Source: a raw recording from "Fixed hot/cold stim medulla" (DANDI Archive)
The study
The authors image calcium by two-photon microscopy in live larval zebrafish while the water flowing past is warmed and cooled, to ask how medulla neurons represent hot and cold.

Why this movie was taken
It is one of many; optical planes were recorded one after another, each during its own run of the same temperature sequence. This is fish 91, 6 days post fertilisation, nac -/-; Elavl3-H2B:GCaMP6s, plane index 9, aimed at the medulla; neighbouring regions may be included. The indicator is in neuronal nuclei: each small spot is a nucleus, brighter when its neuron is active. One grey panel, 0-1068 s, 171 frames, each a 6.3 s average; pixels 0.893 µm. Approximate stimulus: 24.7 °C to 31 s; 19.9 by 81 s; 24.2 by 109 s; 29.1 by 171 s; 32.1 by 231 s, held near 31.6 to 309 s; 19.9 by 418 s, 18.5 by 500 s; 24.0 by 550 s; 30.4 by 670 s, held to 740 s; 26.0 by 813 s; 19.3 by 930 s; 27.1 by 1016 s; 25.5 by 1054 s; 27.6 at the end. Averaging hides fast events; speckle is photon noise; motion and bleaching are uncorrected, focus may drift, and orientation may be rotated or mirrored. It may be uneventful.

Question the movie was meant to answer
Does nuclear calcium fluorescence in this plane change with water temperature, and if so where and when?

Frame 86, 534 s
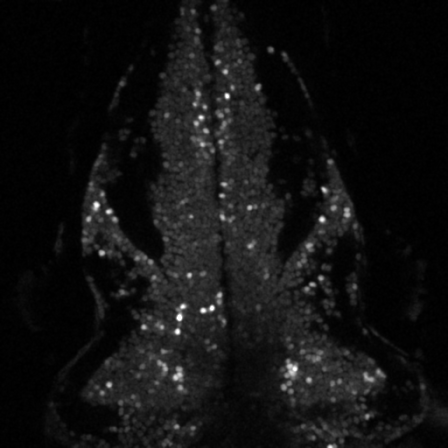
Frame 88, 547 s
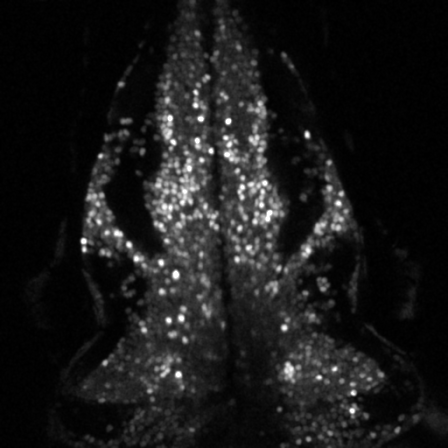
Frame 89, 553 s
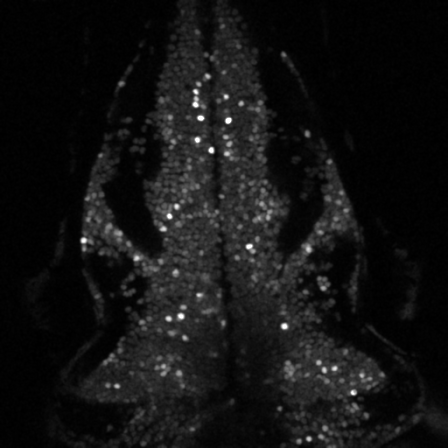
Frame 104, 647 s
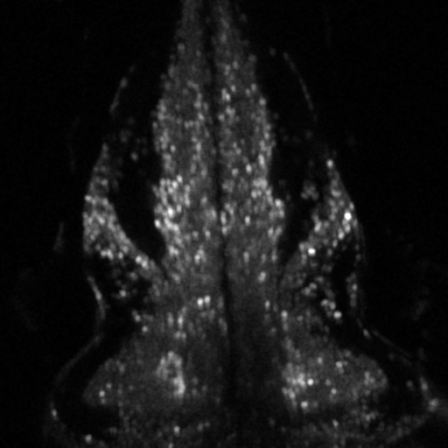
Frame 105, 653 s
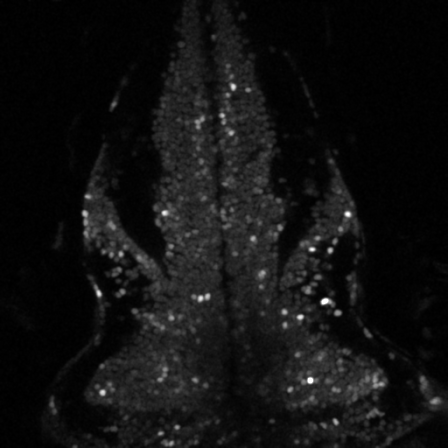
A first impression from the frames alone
Medial rostral clusters become active before two of the large bursts, then join the burst. Seen: the clusters are distinct at 515 and 534 s, before the 540-547 s burst, and again from 961-980 s, still partly visible at 999 s, before the 1005 s burst; they are intense during the bursts and at 647 s. The rise starts in cold water, so neither warming nor the movement itself explains its onset. Inference: a ramping, preparatory or state signal that raises the chance of a swim once warming begins, or a late cold response that happens to precede both bursts. At 635 s, before the 647 s burst, only a weak one-sided group is visible, so the lead is not universal.

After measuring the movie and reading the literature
Paired hindbrain cell clusters pulse without large bursts
In one larval zebrafish, small matched groups of cells at the front of the hindbrain pulse in step with cells at its far back; in three recordings they were strongly active before only five of twelve large bursts, each after a cold spell, and most of their pulses were not followed by a burst within a minute.

Two tests this case needs cannot be run: tail movement at the raw rate, and imaging at constant focus. The motor role and the heat dependence are therefore unproven.

The first reader saw compact groups of nuclei, one on each side of the rostral hindbrain, light up before two brain-wide bursts. The groups are real. Six core nuclei rise at 484-496 s, peak near 515 s, pulse again at 534-540 s and are dark by 565 s; they rise again at 905-917 s, pulse at 961-968 s, decline, and fire at 1005 s. At 484 and 496 s the frames are sharp and nearly still, while the smear measure detects the bursts. Averaging over 6.3 s could hide brief swims, and drift may contribute to the dip near 521-528 s.

The preparatory reading is not supported. Across three planes of this fish, nuclei reselected by a common rule were strongly active before 5 of 12 bursts, all after cold, and their activity was falling before all five. Of 32 pulses away from bursts, 20 had no burst within 60 s; 12 did, against about 8 expected. Plane 11 stayed active through 450-550 s with no comparable burst near 540 s. A weak bias remains possible.

A simple cold sensor is also a poor fit. The cells pulse in mild water, and their steps come at different times in runs of nearly the same stimulus. Nuclei chosen solely from 452-534 s as following the cluster are concentrated in the caudal-most medulla (13 of 52, against 8 of 390 elsewhere), and keep following it in windows not used for selection. Planes 10 and 11 contain similar nuclei; two other fish do not convincingly.

Several results cut against a stronger story. Cold exceeds heat in 30 of 31 selected nuclei, but also in 338 of 502 neighbours. Mild exceeds heat in 19 of 31 against 103 of 502, yet the tissue patch matches its reference less well in heat, so cells may have left the plane. The left core was active at 30-32 C during the 214-239 s event. Nuclei with many caudal partners are as common in the middle hindbrain.

My inference, about 45% likely, is an ensemble tied to weak swimming or another small motor act, most active in cold, which makes it appear to foretell bursts that follow cold. The nearest opened paper, PMC10545542, describes a locomotor region at the isthmus/rhombomere 1 boundary and swim-sustaining cells in the caudal medulla. In-phase sides argue against the turning region of PMC4841782. What might be new is only the temperature dependence, from one fish.

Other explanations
1. Preparatory or ramping signal for large bursts (about 10%). For: high before 5 of 12 bursts; 12 of 32 non-burst pulses have a burst within 60 s against about 8 by chance. Against: all 5 slopes negative, 7 of 12 bursts lack a high pre-level, 20 of 32 pulses lack a burst, plane 11 has no comparable burst at 540 s. A weak bias is not excluded.
2. Cold sensory or slowly adapting cold response (about 20%). For: strongest below 20 C; 30 of 31 nuclei cold above hot. Against: stepwise, run-dependent timing; active in mild water; weak at the first cold epoch (75 s, 1.2-1.6 in planes 9 and 10).
3. Respiration, fin, posture or arousal output (about 15%). Fits the same coupling; not separable here.
4. Small unseen movements at 484-534 s (part of the best explanation). No smear beyond noise was seen, but 6.3 s averages hide brief bouts; the raw-rate test cannot be run here.
5. Focus or smear creating the pulses (under 5%), against sharp frames and 0.1-0.2 px steps. Focus creating the apparent silence in heat is much more plausible, about 30%.

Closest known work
PMC10545542 (nearest; opened in passages): mesencephalic locomotor region at the isthmus/rhombomere 1 boundary, about 31% of cells motor-correlated, and caudal-medulla V2a cells that sustain forward swimming. Same: compact bilateral rostral site with medial caudal-medulla partners. Different: behaviour, atlas position and cell types are known there and absent here. What is left as new is only the possible cold/mild-versus-heat dependence, in one fish and not focus-proof.
PMC4841782 (opened in passages): ARTR, rhombomeres 2-3, left and right antiphasic and predictive of turn direction; here the sides are in phase.
PMC12151342 (opened in passages): temperature and motor history combined in mixed-selectivity cells; this site and slow protocol not seen in those passages.
PMC12803470 (abstract only): state models of ARTR.
Pre-movement cerebellar ramping in a larval heat task was recalled from memory and not found; a lead only.

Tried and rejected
Box-mean traces mixed cluster and cold neighbours; replaced by nuclei. Unseeded synchrony searches (checks part 2, 29) failed their positive control and were discarded. The caudal-partner ranking recovered the cluster in the main movie. The fish-62 pair was rejected as a repeat. A check core selection in planes 10 and 11 was circular for temperature and replaced by a check. Smear and shift as causes of the pulses were rejected; focus as a cause of silence in heat was not.

